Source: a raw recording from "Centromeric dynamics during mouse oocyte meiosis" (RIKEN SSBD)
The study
A collection of confocal time-lapses of mouse oocytes in meiosis, on SUMO, PIAS ligases, Sgo2 and PP2A at centromeres, and on centromeric cohesion. It includes oocytes expressing dominant-negative PIAS tethered to kinetochores through CENP-C, with a Rec8 fragment that is, by its name, either cleavable (Rec8f) or non-cleavable (Rec8f(nc)).

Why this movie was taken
It is one recording of the Rec8f (cleavable) version; others in the set show the same construct or the non-cleavable one. Nobody chose it for what it shows, so it may be uneventful. Left: green, mNeonGreen-PIAS(dn)-Rec8f-CENP-C; magenta, H2B-mCherry (chromosomes); maximum projection of 10 planes 2.6 µm apart, so depth is lost. Right: transmitted light, middle plane only. Field 30 µm, 0.119 µm per pixel. 145 frames about 5.58 min apart, 0 to 803.2 min; the stage at the first frame is not recorded. Smoothed, gamma 0.8, one fixed contrast per channel for this movie, so a weak channel may show mostly background; bleaching uncorrected. Three frames are missing and black. Whole-field jumps are probably the microscope re-centring.

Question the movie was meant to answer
When and where, if at all, is the green fusion detectable relative to the chromosomes, and how do the chromosomes behave over the recording?

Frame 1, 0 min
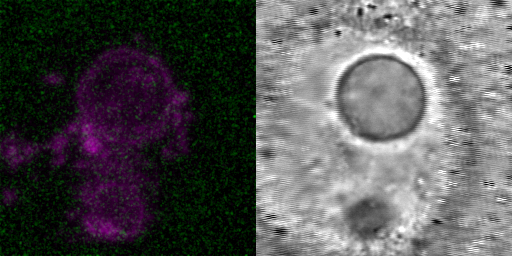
The cell is a fully grown mouse oocyte held in prophase I, before its nucleus (the germinal vesicle) breaks down. H2B-mCherry marks chromatin wrapped around a nucleolus about 10 µm across and around a smaller second one, with further clumps between and beside them. That resembles the surrounded-nucleolus arrangement, known from other work to accompany transcriptional silencing and competence to mature. In transmitted light the large nucleolus is sharp and round within smooth nucleoplasm bordered by granular cytoplasm, so the nucleus appears intact.

On resuming meiosis, an oocyte normally dissolves its nuclear envelope, condenses its bivalents and aligns them on a spindle over several hours. Separase then cleaves Rec8 cohesin along the arms to part homologues, while Sgo2-PP2A protects centromeric Rec8 so that sister chromatids stay paired until meiosis II.

The fusion uses CENP-C to bring dominant-negative PIAS to kinetochores, probably to disturb SUMO ligase activity there. The cleavable Rec8 piece presumably lets separase cut the mNeonGreen-PIAS part free at anaphase I, confining the disturbance to meiosis I.

For now mNeonGreen gives only scattered speckle, with no foci on the chromatin. The fusion may be unexpressed, not yet accumulated, or below detection; this frame cannot say which.

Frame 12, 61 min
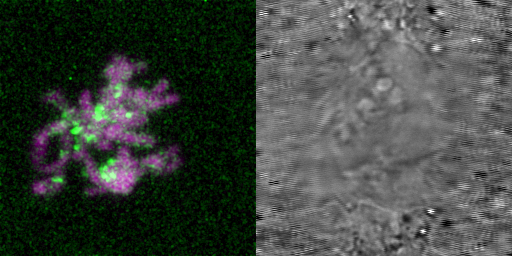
The oocyte has resumed meiosis: its germinal vesicle broke down between 33 and 39 min, probably driven by rising CDK1 activity. Until 33 min a smooth nuclear border and round nucleoli persisted. By 39 min that border was lost and the large nucleolus had shrunk to an irregular remnant, as H2B-marked chromatin released from its surface began to condense. By 61 min the chromatin is a compact, brighter mass with arm-like projections, probably condensing bivalents, not yet aligned on a plate.

The fusion appears as foci on chromosomes only after breakdown: absent at 39 min, first visible as a few clusters at 45, clear at 50 and stronger at 61. Clusters on the chromatin suggest kinetochores or centromeres, as CENP-C targeting predicts, though no independent marker confirms it. Before breakdown the faint mNeonGreen-channel haze is lower in the nucleus than in the cytoplasm, about half by 33 min, and it evens out by 39. The fusion was therefore probably held in the cytoplasm until the envelope opened, although autofluorescence could give the same contrast and new translation could contribute. A fainter haze along the arms may be weaker chromatin binding, or out-of-focus or bleed-through signal.

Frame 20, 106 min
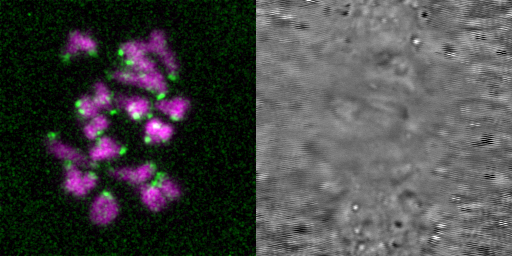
The oocyte has resolved its condensed chromatin into separate bivalents, consistent with early prometaphase I. From 61 to 89 min the mass loosened into thick, linked strands. Between 89 and 100 min most links were lost, leaving compact, brighter H2B bodies spread over about 20 µm by 106 min. Condensin and topoisomerase II probably drive the compaction and untangling, while growing microtubules likely push or pull the bivalents apart, but no spindle is resolved. Fewer than the expected 20 bodies can be distinguished, probably because some overlap in projection, and they form no plate.

The fusion now sits in compact foci at chromosome tips and edges, often one or two per body. Mouse chromosomes are telocentric, so this strengthens the centromere/kinetochore reading. The haze over the arms has faded while H2B brightened, which argues against simple bleed-through; weakly bound fusion may have left the arms, or out-of-focus signal may have dropped as the mass opened.

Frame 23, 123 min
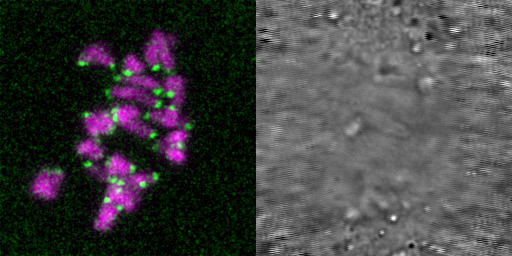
The bivalents are still in prometaphase I, being rearranged rather than aligned. Their order changes from frame to frame. By 123 min most have gathered into a somewhat narrower, elongated group, with a small chromosome-free gap inside it, while one bivalent at its flank, still close to its neighbours at 112 min, has become isolated by a few micrometres. Its faint foci lie on the side facing the group, compatible with kinetochores being pulled inward or with the body simply lagging. Known work shows bivalents collecting into a belt around the early microtubule mass before congression; this could be its start, but projection and cell rotation could also produce it.

Several bivalents are now long or bowed, with a fusion focus at each end, as expected if homologous centromeres face opposite ways. Microtubules may be stretching them, probably through lateral contacts, since stable end-on attachment normally comes hours later in mouse oocytes. The foci keep their place on chromosome tips without clear change in brightness, so the fusion seems stably bound.

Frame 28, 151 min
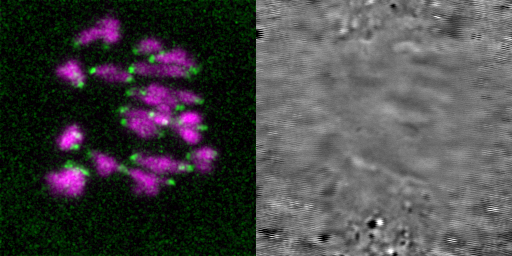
The bivalents are being turned onto a shared axis, which suggests that the microtubule array is becoming bipolar. At 123 min only a few lay parallel in a mixed group; by 145 to 151 min most of the main group are long, roughly parallel bars, many with a fusion focus at each end. Homologous centromeres are therefore probably being drawn toward opposite sides. The transmitted-light streaks run the same way within the organelle-poor zone, but they may be the bivalents themselves rather than spindle fibres.

Congression is incomplete. More compact, unstretched bivalents have separated along one flank, one by 134 min and another by 145 min, besides the one already isolated. Their foci lie mainly toward the group, in some clustered on one face, compatible with both homologues being pulled the same way or not yet bioriented; projection prevents a firm assignment. Such stragglers are common in normal prometaphase I, so they do not show a PIAS(dn) effect. The fusion stays at the chromosome ends under this apparent tension.

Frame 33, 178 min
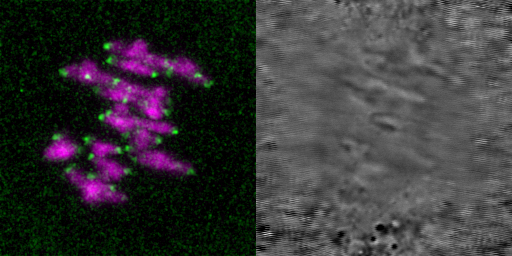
The bivalents are still congressing in prometaphase I, with the stragglers being gathered into the bipolar array. The clearest case is the bent bivalent at one end of the group: by 162 min it forms a V with a fusion focus at each arm tip, both facing the group and its apex, probably a chiasma, trailing. It reaches the group by 167 min and is indistinguishable within it by 173. That supports the idea that both homologous centromeres can be pulled the same way before biorientation, probably by lateral microtubule contacts and kinetochore motors. A nearby compact bivalent joined by about 162 min.

Alignment remains incomplete: at the opposite end, one compact bivalent is still offset at 178 min, and centromere foci remain staggered rather than forming two opposing rows. Most bivalents keep a common axis, which has tilted together with the transmitted-light streaks, so the spindle or whole oocyte has probably turned. The fusion stays on chromosome tips, with no sign of homologue separation or of its release.

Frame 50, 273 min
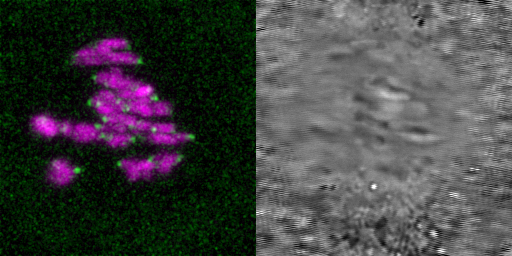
The oocyte is still in prometaphase I: its bivalents are held in a bipolar array but keep slipping out of alignment. Between 195 and 223 min the central bivalents drew into a compact, plate-like group with fusion foci along both sides, as expected if homologous centromeres face opposite poles. That order was not kept, and by 273 min the foci are staggered again.

The stragglers behave differently. One compact bivalent at the group's edge at 195 min was displaced toward one pole by 206 and still out at 223 min, its clearest focus facing the group, and had rejoined between 229 and 234 min. Toward the opposite pole, others remain unaligned at 273 min, one with a single focus facing inward. Cycles of attachment, Aurora kinase-driven release and reattachment probably underlie this. About four hours after breakdown, such instability can be normal, so it does not establish a PIAS(dn) effect.

The foci persist but are about a quarter fainter than at 178 min, continuing a fade that began by about 130 to 150 min. No homologues have separated, and foci fade comparably in another oocyte with this construct that never enters anaphase, so bleaching, depth or slow turnover explains the loss better than separase.

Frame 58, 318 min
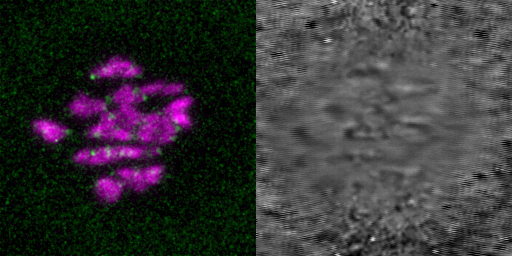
The oocyte remains in prometaphase I, recruiting one straggling bivalent while others hold away from the equator. The compact bivalent at the lower flank moves from a poleward position to beneath the main group, reaching a neighbour's side by 318 min. At 301 min it shows two fusion foci, one on each shoulder and separated along the spindle axis, where a single inward focus was clear at 273 min. Its homologous centromeres may be turning toward opposite poles, although rotation in projection could also reveal a hidden focus.

The other straggler comes apart from the bar beside it by 296 min and stays out toward one pole, its focus facing inward at 312 to 318 min. That fits a centromere-led pull toward the equator that has not yet succeeded. Meanwhile the central group loosens, and a bright, probably overlapping, body reaches its opposite edge, so no stable plate has formed.

Foci persist on chromosome ends but are fainter, for the reasons already considered. Nothing indicates anaphase or separase release of the fusion.

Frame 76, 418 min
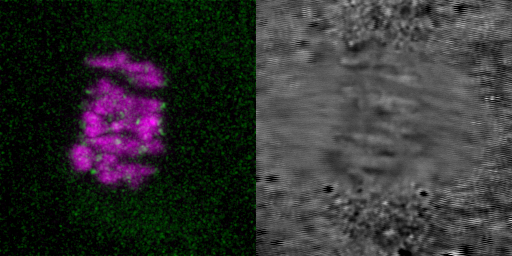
The oocyte has brought nearly all its bivalents to the equator, moving from unstable prometaphase toward a metaphase I arrangement about 6.3 h after breakdown. The stragglers do not travel in steadily. The distant one jumps inward within one frame, reaching the group's edge by 346 min, parts from it again by 368 and stays out to 390, then docks by 396 to 402 min. A compact bivalent at the lower flank slips poleward by 357 to 368 min, with a focus facing the group, then rejoins by about 380. Such capture, release and recapture fits attachments that are still being corrected. The bright body at the opposite edge is drawn in last, and the chromosome mass narrows along the spindle axis from about 19 to 11 µm.

By 418 min fusion foci lie along both pole-facing sides, more clearly on one, consistent with increasingly stable end-on, bioriented attachments. One compact body still protrudes, so alignment is incomplete. Transmitted-light streaks now extend well beyond the chromosomes on both sides, so at least these are probably spindle fibres rather than bivalents.

The dim foci persist and homologues remain joined, giving no sign of separase activity. Congression therefore still proceeds with this fusion present.

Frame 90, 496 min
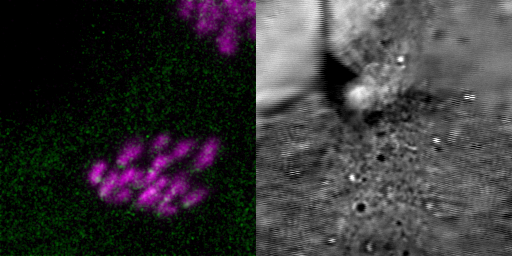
The oocyte has entered anaphase I, starting at about 485 min, some 7.5 h after germinal vesicle breakdown, and parted its homologues by 491. Before this, the spindle fibres and bivalents turned together through more than 90°, and the cell edge came into view from 469 min. This suggests the spindle was relocating and turning toward the cortex, probably through actin, although whole-oocyte rotation could contribute.

At 485 min the compact plate of 480 has broadened into many short, slender, parallel rods, as expected if homologues are just coming apart. By 491 min they form two sets about 18 µm apart, with single rods trailing between them, and the cell surface is already indented between the sets. By 496 min they are at least 20 µm apart and no laggard is seen. One set lies beyond the indentation, so the first polar body is probably being extruded. Checkpoint silencing, APC/C activation and separase cleavage of arm Rec8 probably drove this, so PIAS(dn) did not block it here.

The retained set keeps faint mNeonGreen patches, some at poleward tips, but few sharp foci. Foci had been fading throughout meiosis I and were already at their dimmest at 480 min, so no abrupt loss marks anaphase here. Another oocyte with the same construct does lose nearly half its focus contrast as homologues part, so release by separase is plausible, but here neither complete cleavage nor retention is established.

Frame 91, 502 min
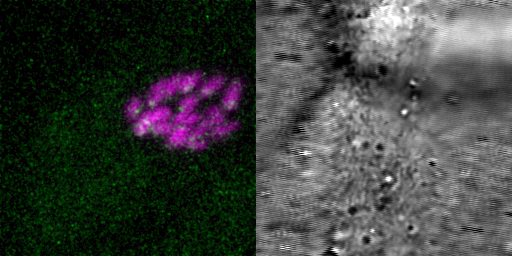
The oocyte is in late anaphase I, and its retained chromosomes are drawing closer together while remaining individually resolved. At 496 min they were mostly slender, parallel rods. By 502 min several abut in a slightly tighter group around a few chromatin-poor gaps, probably as spindle pulling relaxes and the chromosomes gather near the pole. They have not decondensed, and no nucleus has formed. The partner set has left the field with the overall shift, so its separation can no longer be measured. Transmitted light shows dark cleft-like borders flanking the granular polar-body region, compatible with continuing cytokinesis but not proof of closure in one plane.

Faint mNeonGreen patches persist, several at chromosome ends facing away from the polar body, where kinetochores lead. They look no weaker than at 496 min. Because separase cutting should free mNeonGreen with PIAS(dn), this favours some fusion remaining uncut, though the signal is near background and bleed-through from H2B could contribute.

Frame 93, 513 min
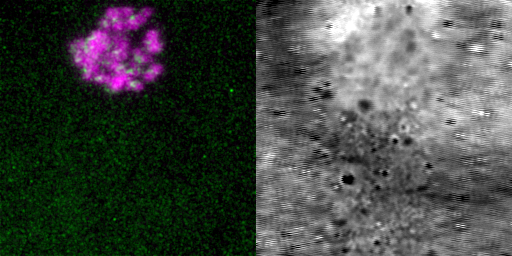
The oocyte is passing from late anaphase I towards telophase I or the meiosis II transition, with its retained chromosomes gathering together while still condensed. The set goes from an oval of roughly parallel rods, about 14 by 9 µm, to a rounder cluster about 11 µm across by 513 min. Its members look shorter and less aligned, and those on one side have merged in projection. Loss of poleward tension as the anaphase spindle is remodelled could explain this, but so could the set turning to be seen more end-on. Smooth, granule-poor cytoplasm surrounds the chromosomes, with no nuclear border. The polar-body cleft is not identifiable here, so completion of cytokinesis cannot be judged.

The fusion is clearer, with several compact foci on the chromosomes at 508 and 513 min. This strengthens the case that some mNeonGreen remains at or has returned to centromeres: incomplete cleavage, local Sgo2-PP2A protection or newly made fusion are possible, though a shallower position could also sharpen it.

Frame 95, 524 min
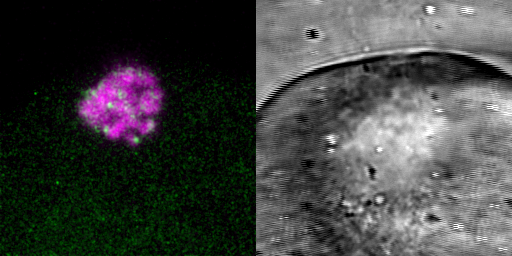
The oocyte is drawing its chromosomes into a tight cluster, probably passing through the brief telophase I-to-meiosis II transition, when a new spindle assembles without an intervening nucleus. The gaps among the H2B-marked chromosomes mostly close by 519 min, and by 524 min the group is about 10 µm across, with individual bodies hard to separate. Loss of anaphase pulling probably lets them gather, though turning or overlap in projection could contribute. No nuclear border is seen.

The cell surface came into view at 519 min and, at 524 min, lies within a few micrometres of the cluster in projection. Its broad, gentle curve fits the oocyte better than a small polar body, supporting the reading that this is the retained set. No polar body or cleft is visible here, so the completion of cytokinesis remains unknown.

Fusion foci persist on the cluster, some at the edge facing the cell interior in both later frames. That strengthens the case for centromeric mNeonGreen surviving or returning after anaphase I. A weak cytoplasmic signal fades near the cell surface, so some of it may be soluble fusion or autofluorescence.

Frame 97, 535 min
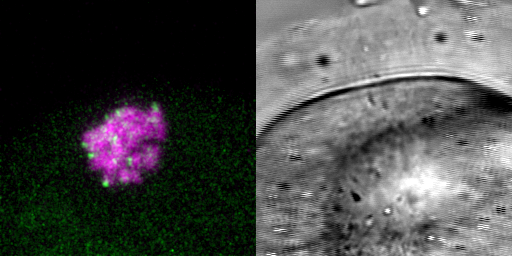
The oocyte keeps its retained chromosomes condensed and tightly gathered while they are probably being reoriented for meiosis II. The H2B cluster stays about 10 µm across, with dark gaps at 530 min and a notch in one side at 535, and no nuclear border appears.

The fusion foci are rearranged: at 524 min several lay toward the cell interior, whereas by 535 min distinct foci dot much of the rim, including the side facing the cortex. Centromeres are therefore no longer biased toward one side, as expected if anaphase pulling has ended and new microtubules are capturing sister kinetochores. Turning of the whole cluster could also do this, and no two-sided spindle is resolved. Foci in successive frames further support mNeonGreen at centromeres after anaphase I, whether uncut, protected or newly loaded.

The gap between cluster and cell surface widens from about 1 to 3 µm, but rotation or focus could account for that. A smoother zone also emerges beneath the surface, possibly organelle-poor cortex or an overlapping polar body.

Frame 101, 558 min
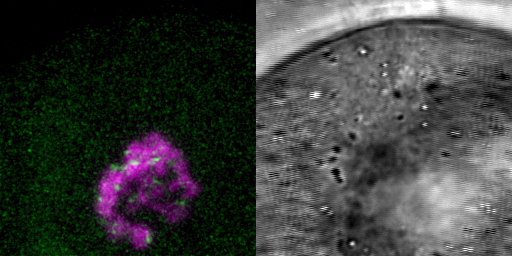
The oocyte is opening its tight chromosome cluster into a ring, most likely because microtubules growing among the chromosomes are building the meiosis II spindle. The notch seen at 535 min deepens at 541, becomes a central chromatin-poor hollow by 547 and a clear horseshoe by 552. By 558 min the H2B-marked set spans about 12 by 13 µm, with dimmer bodies inside. In meiosis I, chromosomes are known to form a similar belt around the early spindle; a plate turned end-on could also look like this.

Fusion foci dot mainly the outer rim until 552 min, then several lie within or along the inner side of the arc at 558. Inward-facing centromeres would fit capture by central microtubules, though rotation could reposition them. Detectable foci still argue against complete, lasting loss at anaphase I.

The gap to the visible cell edge grows steadily from about 3 to 13 µm. The oocyte may be rolling or the chromosomes moving inward; projection cannot separate these. No nucleus forms, and sister separation is not evident.

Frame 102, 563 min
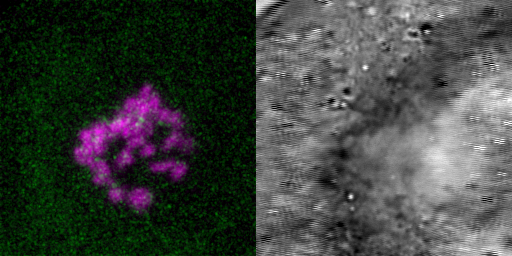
The oocyte is loosening its chromosome ring into an open, irregular array, probably as microtubules growing among the chromosomes push or pull them outward while the meiosis II spindle forms. The H2B-marked set expands from about 12 by 13 µm to 14 by 15 µm within one frame. The single hollow at 558 min becomes several gaps, and discrete bodies now stand out inside and along the thinner side, with two at the open end nearly detached from the rest. This spreading favours spindle assembly and prometaphase II-like rearrangement over a finished plate merely turned end-on, although rotation could still add to the apparent size.

Smooth, granule-poor cytoplasm overlaps one side of the group and extends beyond it, as an organelle-excluding spindle might, but no fibres or poles are resolved.

Fusion foci are fewer and fainter, mostly on the thicker arc. With one frame and a near-background signal, focus or bleaching explains this as well as release. Bodies are too crowded to show whether sisters remain paired.

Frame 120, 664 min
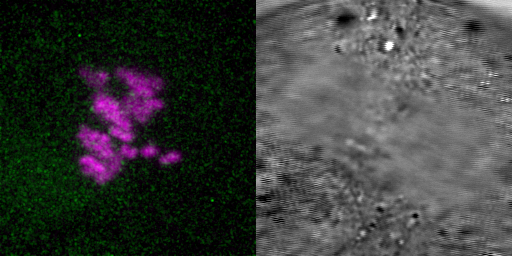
The oocyte has built a bipolar meiosis II spindle and drawn its chromosomes into a loose, imperfect equatorial plate. The opened ring first spread into two irregular rows about 22 µm long by 580 min, and by 597 min outlying chromosomes lay well away on both sides of the main group. By 608 to 614 min, about 2 h after anaphase I, they had gathered into a band across the streaks of a broad, granule-poor zone, probably spindle fibres. This supports the earlier reading of prometaphase II-like spreading, with microtubules then bringing sister kinetochores to the equator.

Order did not hold: one small body lay clear of the plate on one side at 641 min and was gone by 647, and another stood off the opposite side at 653. By 664 min the plate has gaps and a string of small bodies reaches about 6 µm toward one pole. Other mouse oocytes complete prometaphase II congression in roughly 70 min and then hold their chromosomes (PMC6680117), so renewed departures point to attachments that are not yet stable. The bodies could be misaligned chromosomes or prematurely separated sister chromatids; projection cannot tell, and no mass anaphase has begun.

Fusion foci, still discernible at 580 to 597 min, are now nearly lost in background. Bleaching or depth remains as plausible as release.

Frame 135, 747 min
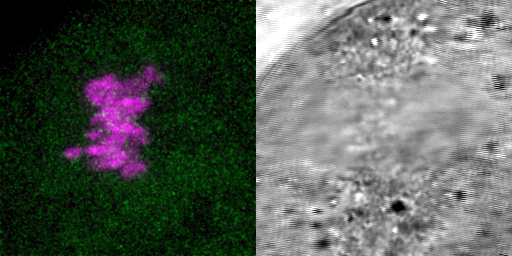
The oocyte is still aligning its meiosis II chromosomes, and gathers most into a tighter plate only after a second round of scattering. The string of small bodies seen at 664 min is absent as such at 675 to 680, but by 686 min small bodies lie toward both poles. At 703 to 708 min one sits 10 to 13 µm from the plate's centre on either side, and bodies remain out at 714. They are back at or beside the plate by 720 min, probably having returned. By 736 min long bars lie parallel to the spindle axis. One small body stands about 10 µm out again at 742, and at 747 min the group is about 13 by 7 µm, with one small body just off it.

This probably reflects unstable attachments being corrected. More than three hours after anaphase I, it is later than the congression timed in other mouse oocytes (PMC6680117). The opposed bodies could be prematurely separated sisters, as weakened centromeric cohesion might allow, but their identity cannot be traced, and misaligned whole chromosomes fit too.

Only an occasional mNeonGreen spot rises above noise, too few to place on centromeres. The broader glow over the chromosomes and cytoplasm grows together with H2B brightness, so it does not report fusion returning. No mass sister separation has occurred.

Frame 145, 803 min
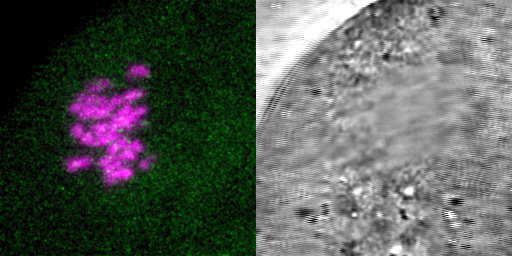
The oocyte ends the recording in meiosis II with chromosomes still jostling about the equator, roughly 5 h after anaphase I. One body lies well out toward the inner pole at 759 min and is gone from there by 764; another lies out toward the cortical pole at 770 to 775, and one stands off the inner side at 781, with no comparable distant body by 786. Displacements toward either pole followed by probable return fit continuing attachment correction better than sisters parting permanently, though bodies cannot be traced between frames. The main group meanwhile loosens, so that by 803 min it is about 9 µm wide with gaps and several peripheral bodies, reversing the tightening seen at 747.

An unfertilised mouse oocyte is expected to arrest at metaphase II, probably here too, but with a stable plate. Another oocyte with this cleavable construct holds a compact plate for its last five hours, whereas one with the non-cleavable version still has bodies far off its plate at the end. The scatter is therefore not an obligatory result of this construct; weakened centromeric cohesion, PIAS(dn) or imaging stress remain possible, and untreated oocytes are lacking. Streaks persist, but the spindle's cortical half becomes less distinct, perhaps through tilting.

A few weak mNeonGreen spots remain near the chromosomes, too close to noise to establish centromeric fusion. No sister anaphase occurs.

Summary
The oocyte resumed meiosis from prophase I, breaking down its germinal vesicle between 33 and 39 min and condensing its chromatin. By 106 min it had resolved distinct bivalents. Those that stretched carried fusion foci at both ends, as expected if homologous centromeres were pulled oppositely, probably by spindle microtubules. From about 150 min most bivalents shared an axis, but stragglers left and rejoined the group, some more than once, until near-complete alignment at 418 min. Homologues began to separate at about 485 min and formed two sets by 491, probably after APC/C activation and separase cleavage of arm cohesin; one set lay beyond a surface indentation, suggesting polar-body extrusion.

The retained chromosomes clustered by 524 min without forming a visible nucleus, opened into a ring by 558, spread by 580, and formed a rough plate across a probable spindle by 608 to 614. Individual bodies then left toward either pole from 641 min to the end, with probable returns. By 803 min the plate was loose, without mass sister separation. Meiosis I therefore proceeded with the fusion present, but no oocyte lacking PIAS(dn) was available to show whether it altered the process.

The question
Partly answered. The fusion is absent from chromatin at 0 and 39 min, first visible at 45, clear in foci at 50, and sharply placed at chromosome tips and edges by 106 to 178 min, consistent with kinetochores. Foci are brightest near 100 to 120 min, then fade gradually, to about 60% of that peak by 273 min, and are weakest just before and during anaphase at 480 to 491. They regain contrast as the chromosomes cluster (508 to 552 min), fall again by 563 and are near noise from about 600. Gradual fading does not need separase: it also occurs in a cleavable-construct oocyte that never enters anaphase and in a non-cleavable one. A second cleavable oocyte does lose nearly half its focus contrast as homologues part, a drop not clearly seen here. So this movie neither proves nor excludes partial cleavage. Chromosome behaviour is clearer: bivalent condensation, unstable congression, homologue separation and unstable meiosis II alignment.

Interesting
1. Fusion foci are seen after homologue separation and are clearest at 508 to 558 min. H2B brightens over the same frames to about 535 min, and broad mNeonGreen over the chromatin also rises during clustering in a non-cleavable oocyte, so compaction or shallower depth explains part of it. Some molecules may also escape cleavage, be protected by Sgo2-PP2A, or be newly loaded. I am fairly confident of the foci, but not of the cause. Bleach-corrected comparison with more Rec8f(nc) oocytes, a second tag on CENP-C, and translation block after anaphase would separate these.

2. Small bodies leave the meiosis II plate toward both poles (notably 703 to 708, 759 and 775 min), later than congression normally ends (PMC6680117). This could be attachment correction or weakened centromeric cohesion. It is not a fixed outcome of the construct: one other cleavable oocyte kept a compact plate, while one non-cleavable oocyte scattered more. The displacement is clear, but identity and return are uncertain. Faster three-dimensional tracking with a bright centromere marker, chromosome spreads and control oocytes would test it.

3. Cytoplasmic mNeonGreen-channel haze is present from the start, lower in the nucleus before breakdown, and roughly doubles by 803 min. It is already rising before anaphase I, and rises at least as much in the cleavable oocyte that never divides, so separase-freed fragment is not needed to explain it. Continued translation of the fusion, autofluorescence or changing depth are likelier; my confidence in any one is low. Uninjected oocytes, whole-cell intensity and immunoblots of fragment size would help.

